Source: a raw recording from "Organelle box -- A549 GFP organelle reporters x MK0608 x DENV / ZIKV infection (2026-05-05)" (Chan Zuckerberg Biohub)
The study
Live A549 human lung adenocarcinoma cells carry one GFP organelle marker and one mCherry virus reporter, with or without dengue or Zika virus, and with the antiviral MK-0608 or its solvent DMSO. With this marker, the archive filmed uninfected DMSO, uninfected MK-0608 (30 uM) and Zika DMSO wells.

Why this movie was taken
It is one of 16 fields of the uninfected DMSO (vehicle) well, E2, a control; fields of one well may overlap. Top left: GFP-SEC61B (endoplasmic reticulum), a maximum projection that may not span the cells' whole depth. Top right: label-free phase, one plane. Bottom left: mCherry pAL17, a Zika translocation sensor; from general knowledge, not the record, such sensors are anchored in the endoplasmic reticulum and move into the nucleus once the viral protease cuts them. Bottom right: merge, GFP green, mCherry magenta. Spinning-disk confocal, 0.353 µm per pixel. Only 4 frames, at 0, 6, 12 and 18 h after the first, so cells can move, divide or detach unseen between them. Fluorescence is shown at gamma 0.7 with fixed contrast and can saturate; bleaching, drift and focus are uncorrected.

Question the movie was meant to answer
Without virus or antiviral, how do the cells, the endoplasmic reticulum marker and the sensor look over 18 h, and does anything change?

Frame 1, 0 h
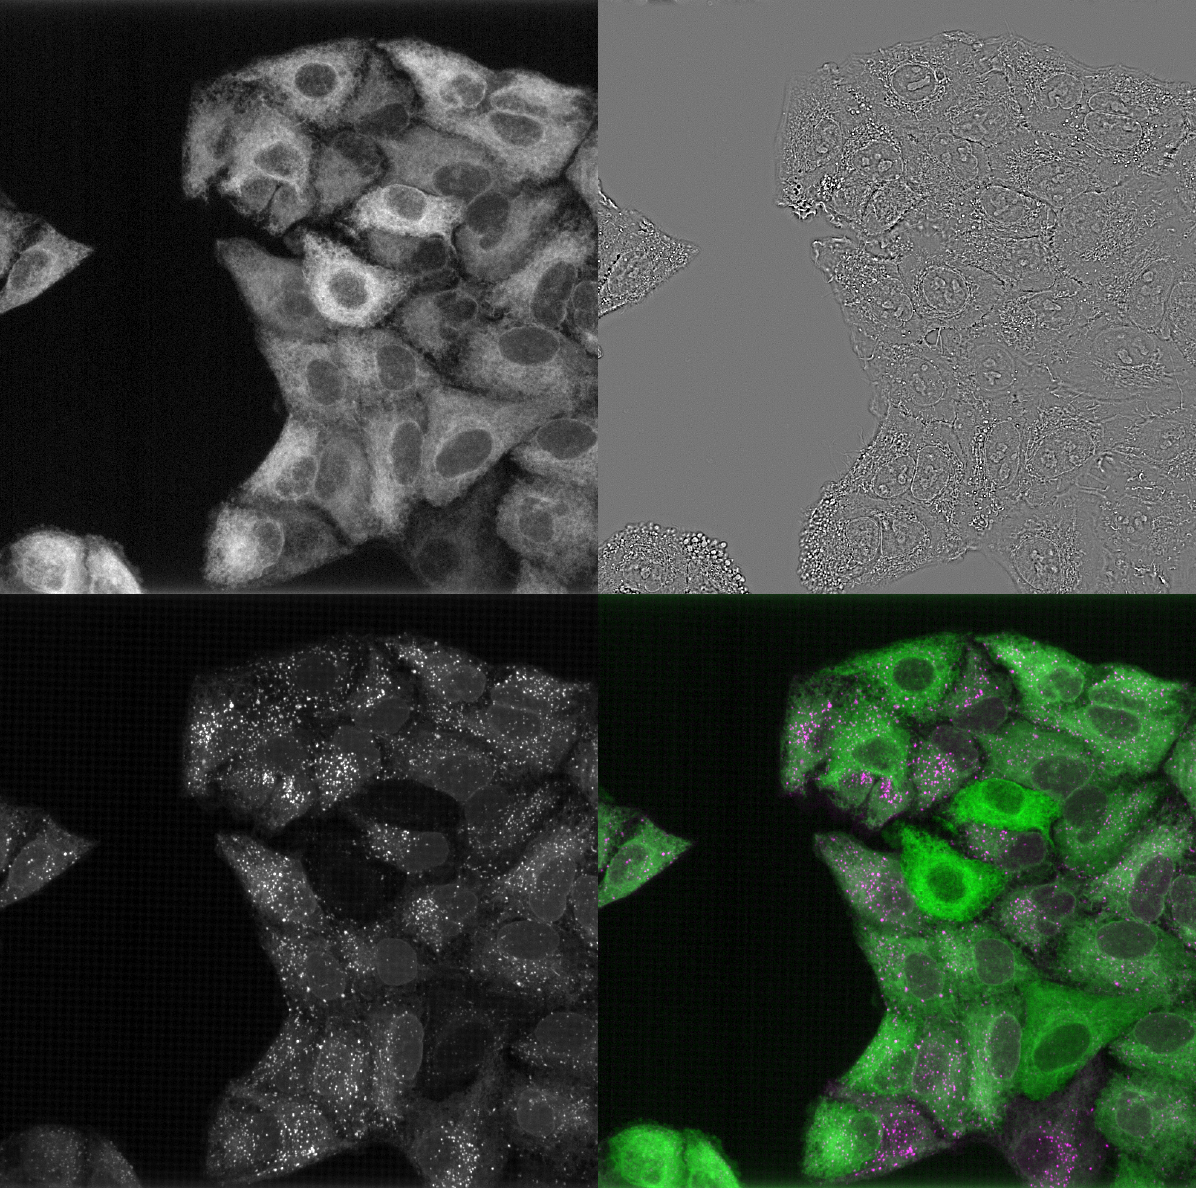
These A549 cells form an epithelial island with a free edge: they are flattened and closely packed inside, while border cells face bare substrate. SEC61B is a subunit of the translocon, the channel through which new proteins enter the endoplasmic reticulum (ER). Its GFP fusion marks a fine cytoplasmic meshwork, densest around the nucleus, and continues into the nuclear envelope as a thin rim around each dark nucleus. Flaviviruses are known to rebuild this membrane into replication sites, and their protease should release the sensor into the nucleus. With neither virus nor drug, this well shows how the ER, the sensor and the cells behave on their own over 18 h.

At the start the cells look healthy, with spread bodies and nucleoli visible in phase; a compact pair across the gap is thicker and more granular. A few nuclei are already folded or lobed, so such shapes belong to the virus-free baseline. The sensor gives a dim cytoplasmic haze, a nuclear rim in some cells, and many bright puncta, probably lysosomes, where mCherry is known to survive digestion [PMC3931630], or aggregates. Several nuclei carry a faint signal that may include out-of-focus light or leaky sensor. Expression varies: two interior cells with very bright SEC61B almost lack sensor, but so does a third with ordinary SEC61B, so the two do not simply trade off and each cell is best compared with itself.

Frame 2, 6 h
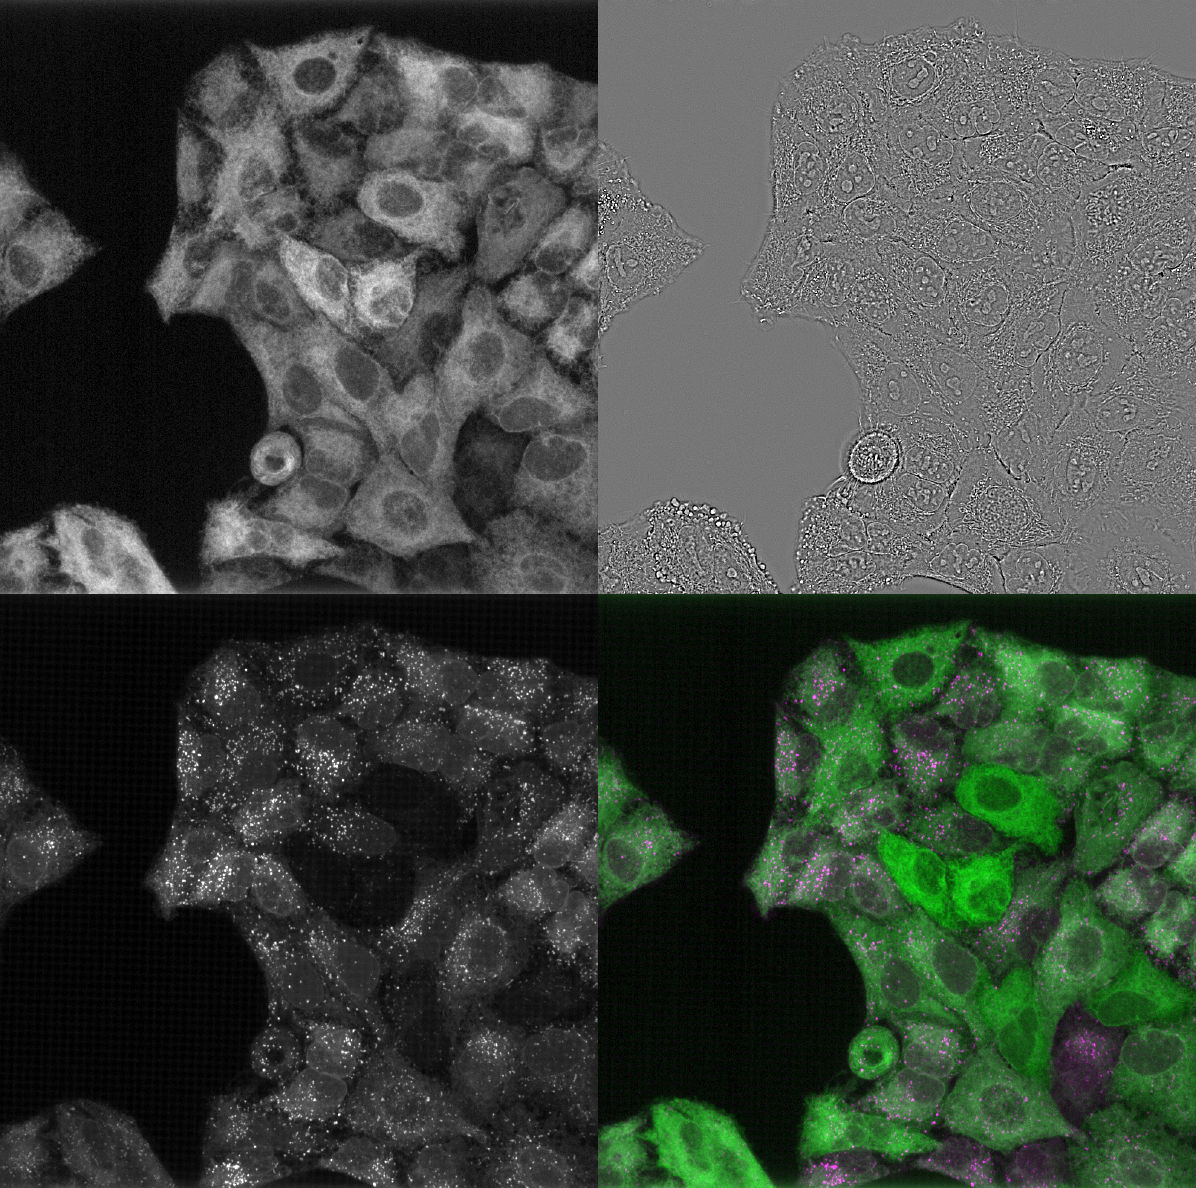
The uninfected cells keep migrating and appear to be proliferating. The cleft in the island's free edge has closed, and border cells beside it now project over bare substrate, probably through crawling and crowding from behind. The compact pair across the gap has spread and flattened, so its thickness at 0 h looks like a temporary state.

One of the two bright-SEC61B, sensor-poor cells is now replaced by two adjacent, smaller cells with the same unusual expression. It probably divided between frames, both daughters inheriting its expression pattern. At the edge, another cell has rounded up, its ER forming a ring around a small dark centre. This fits mitosis, when ER is excluded from the chromosomes, although a cell rounding before detachment could look similar. Inside the sheet, a cell in the place of one with a folded nucleus at 0 h has lost its nuclear outline and nucleoli in phase, and SEC61B crosses the nuclear area in strands instead of drawing a rim; a second interior cell shows the same less clearly. Both could be entering mitosis while still flat, since the nuclear envelope is then absorbed into the ER [PMC3501164], but no chromosome marker confirms it.

In the other spread cells, SEC61B still marks a perinuclear meshwork and nuclear rim. The sensor stays in cytoplasmic haze and puncta with only faint nuclear signal, giving no sign of broad release into nuclei.

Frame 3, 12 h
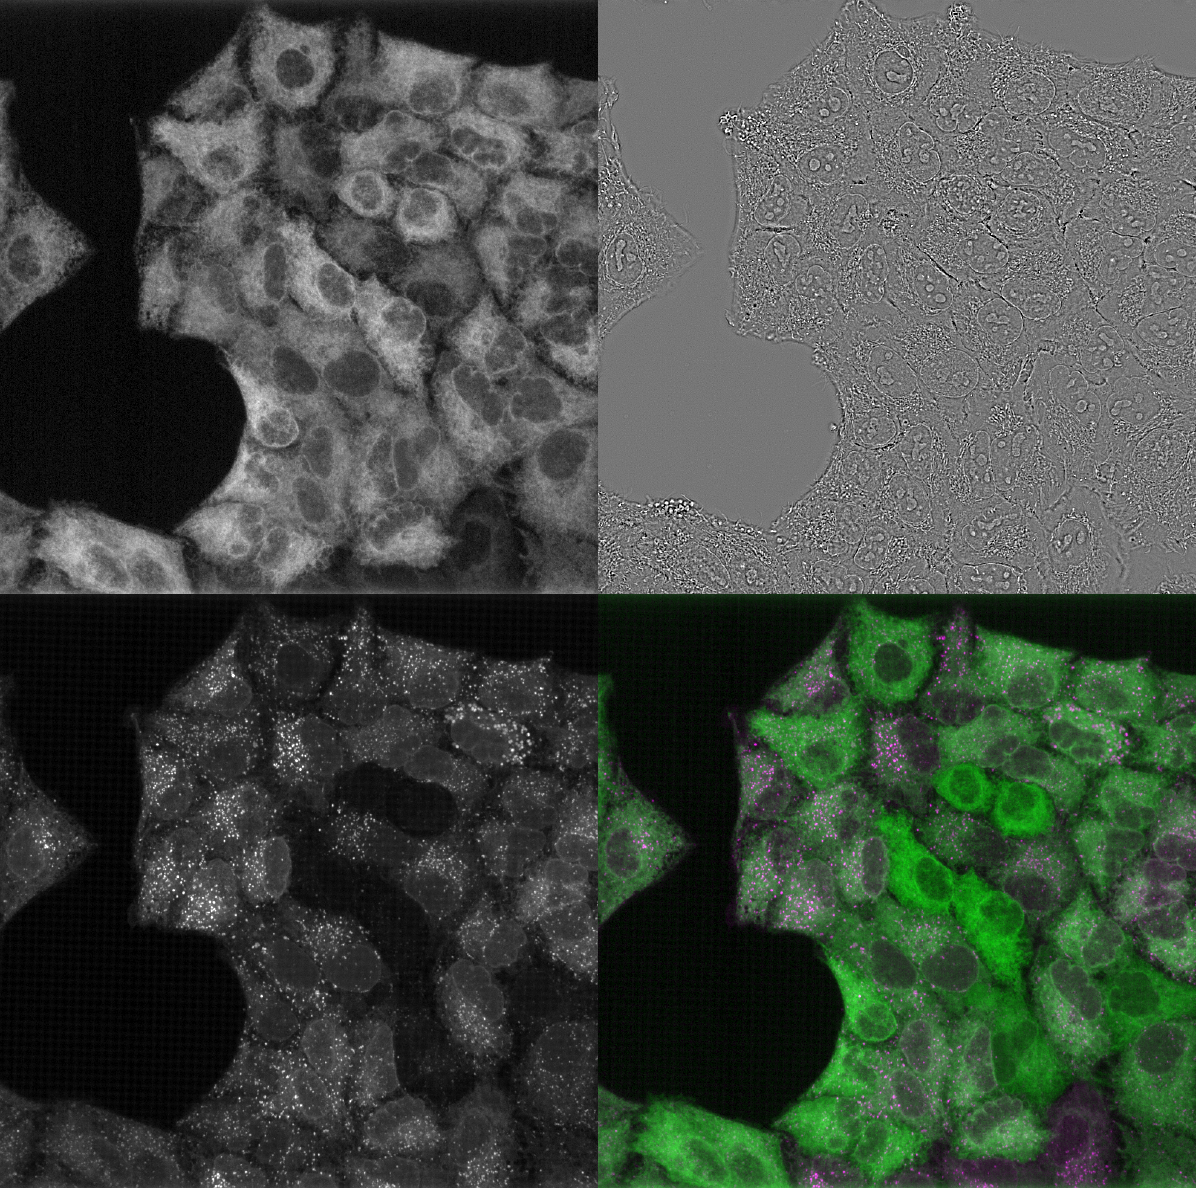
The uninfected epithelium is still growing and closing over bare substrate. The second bright-SEC61B, sensor-poor cell has been replaced by two small, compact sensor-poor neighbours, so it too probably divided. Their SEC61B is now about 1.3 times the field's median, against about 1.8 times in the presumed mother at 0 h, so the lack of sensor is kept while the SEC61B excess shrinks. The earlier pair of presumed daughters has spread into longer, larger cells, as expected when cells re-flatten and grow after mitosis.

The rounded edge cell is gone. A flattened cell with bright ER and a complete nuclear rim now lies nearby, next to a similar cell. They could be its daughters, which favours mitosis over detachment, but six hours unseen leaves their identity uncertain. In the interior, two adjacent cells with lobed nuclei and restored SEC61B rims occupy the place of the cell that had lost its rim at 6 h; it probably divided too, and its line may carry the folded nuclear shape seen there at 0 h. The neighbouring patch of cells has met the island, joining two free edges, and the upper border has advanced.

Elsewhere SEC61B still marks meshwork and nuclear rims. The sensor remains in puncta and haze, with only weak nuclear signal, but its brightest puncta are about a quarter fewer than at 6 h while the haze holds steady.

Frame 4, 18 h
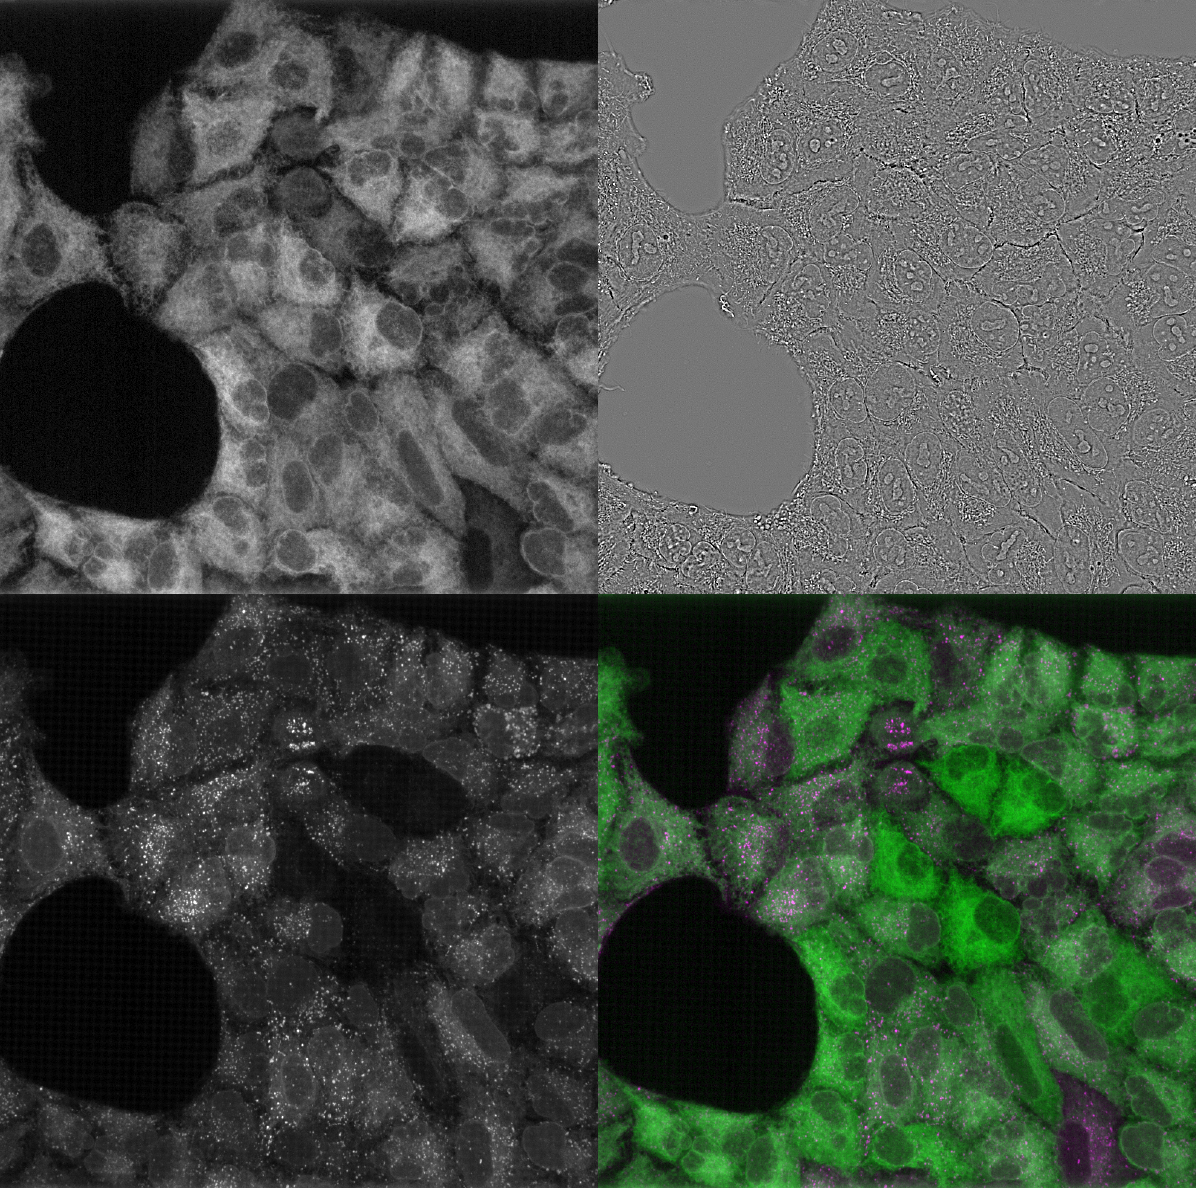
The epithelium keeps closing its gaps without virus or drug. The island's front has met the pointed border cell of a neighbouring group, whose tip had barely moved between 0 and 12 h while the front advanced about 28 µm toward it, so the island did most of the travelling. Their narrow bridge splits the remaining bare substrate into an upper notch and a rounded lower gap that runs out of the field. The lower gap's smooth, concave rim, which moved about 9 µm into the gap in these 6 h, could reflect a contractile actin cable, favoured at concave edges in other epithelia [PMC4510701], but actin is unlabelled here.

The compact bright-SEC61B, sensor-poor pair has spread and enlarged, as the earlier pair did, supporting division followed by re-flattening. Nearby, two round cells with dim ER have replaced a cell that had the same dim ER and crowded sensor puncta from 0 to 12 h. Neither shows a nuclear rim or outline, and their puncta are clustered, in one as a row facing its partner. They are probably its daughters late in division, but no chromosome marker confirms it.

Other cells keep a SEC61B perinuclear meshwork and nuclear rims, and lobed nuclei persist. The sensor haze and weak nuclear signal persist too, but the brightest puncta are now roughly half as numerous as at 0 h, although cells cover more ground. Dilution through growth and division, turnover or bleaching could each explain this. Across the four time points, this control changes through spreading, rearrangement, probable division and fading puncta, not through obvious ER reorganisation or widespread sensor release; brief events between frames could be missed.

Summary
Uninfected A549 cells keep an epithelial sheet spreading by crawling, rearranging and probably dividing, while each interphase cell maintains an ER continuous with its nuclear envelope. At 0 h an island with a cleft in its free edge faces bare substrate; cells cover about 56% of the field then and 75% at 18 h. By 6 h the cleft has closed and edge cells project forward. By 12 h a neighbouring patch has joined the island, and by 18 h the advancing island has met a nearly stationary border cell of a neighbouring group, leaving an upper notch and a rounded lower gap. Probable divisions accompany this spread: one bright-SEC61B, sensor-poor cell is replaced by two similar cells by 6 h, and the other by 12 h; both pairs later enlarge. At 6 h a rounded edge cell has a ring of ER around a dark centre, and a flat interior cell has lost its nuclear rim; two cells lie near or in the place of each by 12 h. At 18 h two round cells without nuclear rims replace a dim-ER cell. Otherwise SEC61B marks a perinuclear meshwork and nuclear rims, while the sensor stays mostly in haze, rims and cytoplasmic puncta.

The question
The movie answers this largely. All four frames show spread, apparently viable cells with an SEC61B meshwork and nuclear rims, and a sensor that is mostly cytoplasmic. In the nuclei that could be outlined, the sensor stays at about three quarters of the surrounding cytoplasm, and none reaches twice it; two Zika-infected fields of the same experiment reach two to four times in typical outlined nuclei by 12 h, so the same measure detects release. Cell positions, crowding and shapes change, and so do the sensor puncta: the brightest fall by almost half over 18 h while the haze holds and the ER stays equally sharp. They also decline in two other uninfected DMSO fields and one MK-0608 field, though in some less strongly, so loss of puncta alone should not be read as infection. Dilution, turnover and bleaching are not separated here. Individual cells vary widely, so sensor-poor or faintly nuclear cells are part of the baseline. Six-hour gaps hide brief events and most lineages. This field has no untreated or infected cells, so it cannot itself test MK-0608 or a DMSO effect.

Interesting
1. Sensor-poor, bright-SEC61B cells seem to pass on their lack of sensor: two at 0 h become four by 12 h. Their SEC61B excess shrinks, from about 1.75 to 1.25 times the field's median by 18 h, partly perhaps because they spread, and a third sensor-poor cell has ordinary SEC61B. They may have lost or silenced the sensor cassette, and in an infected well they could pass for unresponsive cells. Inheritance is likely, but its cause is unknown. Frequent imaging, sorting and measuring sensor DNA and RNA would test it.

2. Several nuclei are lobed or appear clustered, already at 0 h, without virus. In one place a folded nucleus at 0 h is followed by loss of the nuclear rim at 6 h and two neighbours with lobed nuclei at 12 h, as if the shape were renewed through division. Abnormal mitosis, crowding, or overlapping neighbours in the projection could also produce it. The shapes are clear, the cause is not. DNA and lamin staining in three dimensions, with lineage tracking, would distinguish these.

3. The gap has a smooth, concave rim at 12 and 18 h that keeps advancing, at about 1.6 µm per hour in the last interval. This suggests tension along its edge, perhaps from an actomyosin cable, which concave edges favour in other epithelia [PMC4510701]; concave edges there also turn the nearby ER from tubules into sheets [PMC12527913], which this resolution does not settle. Confidence is low, since crawling alone might produce the rim. Actin and myosin labels, laser cuts of the rim, and myosin inhibition would test this.

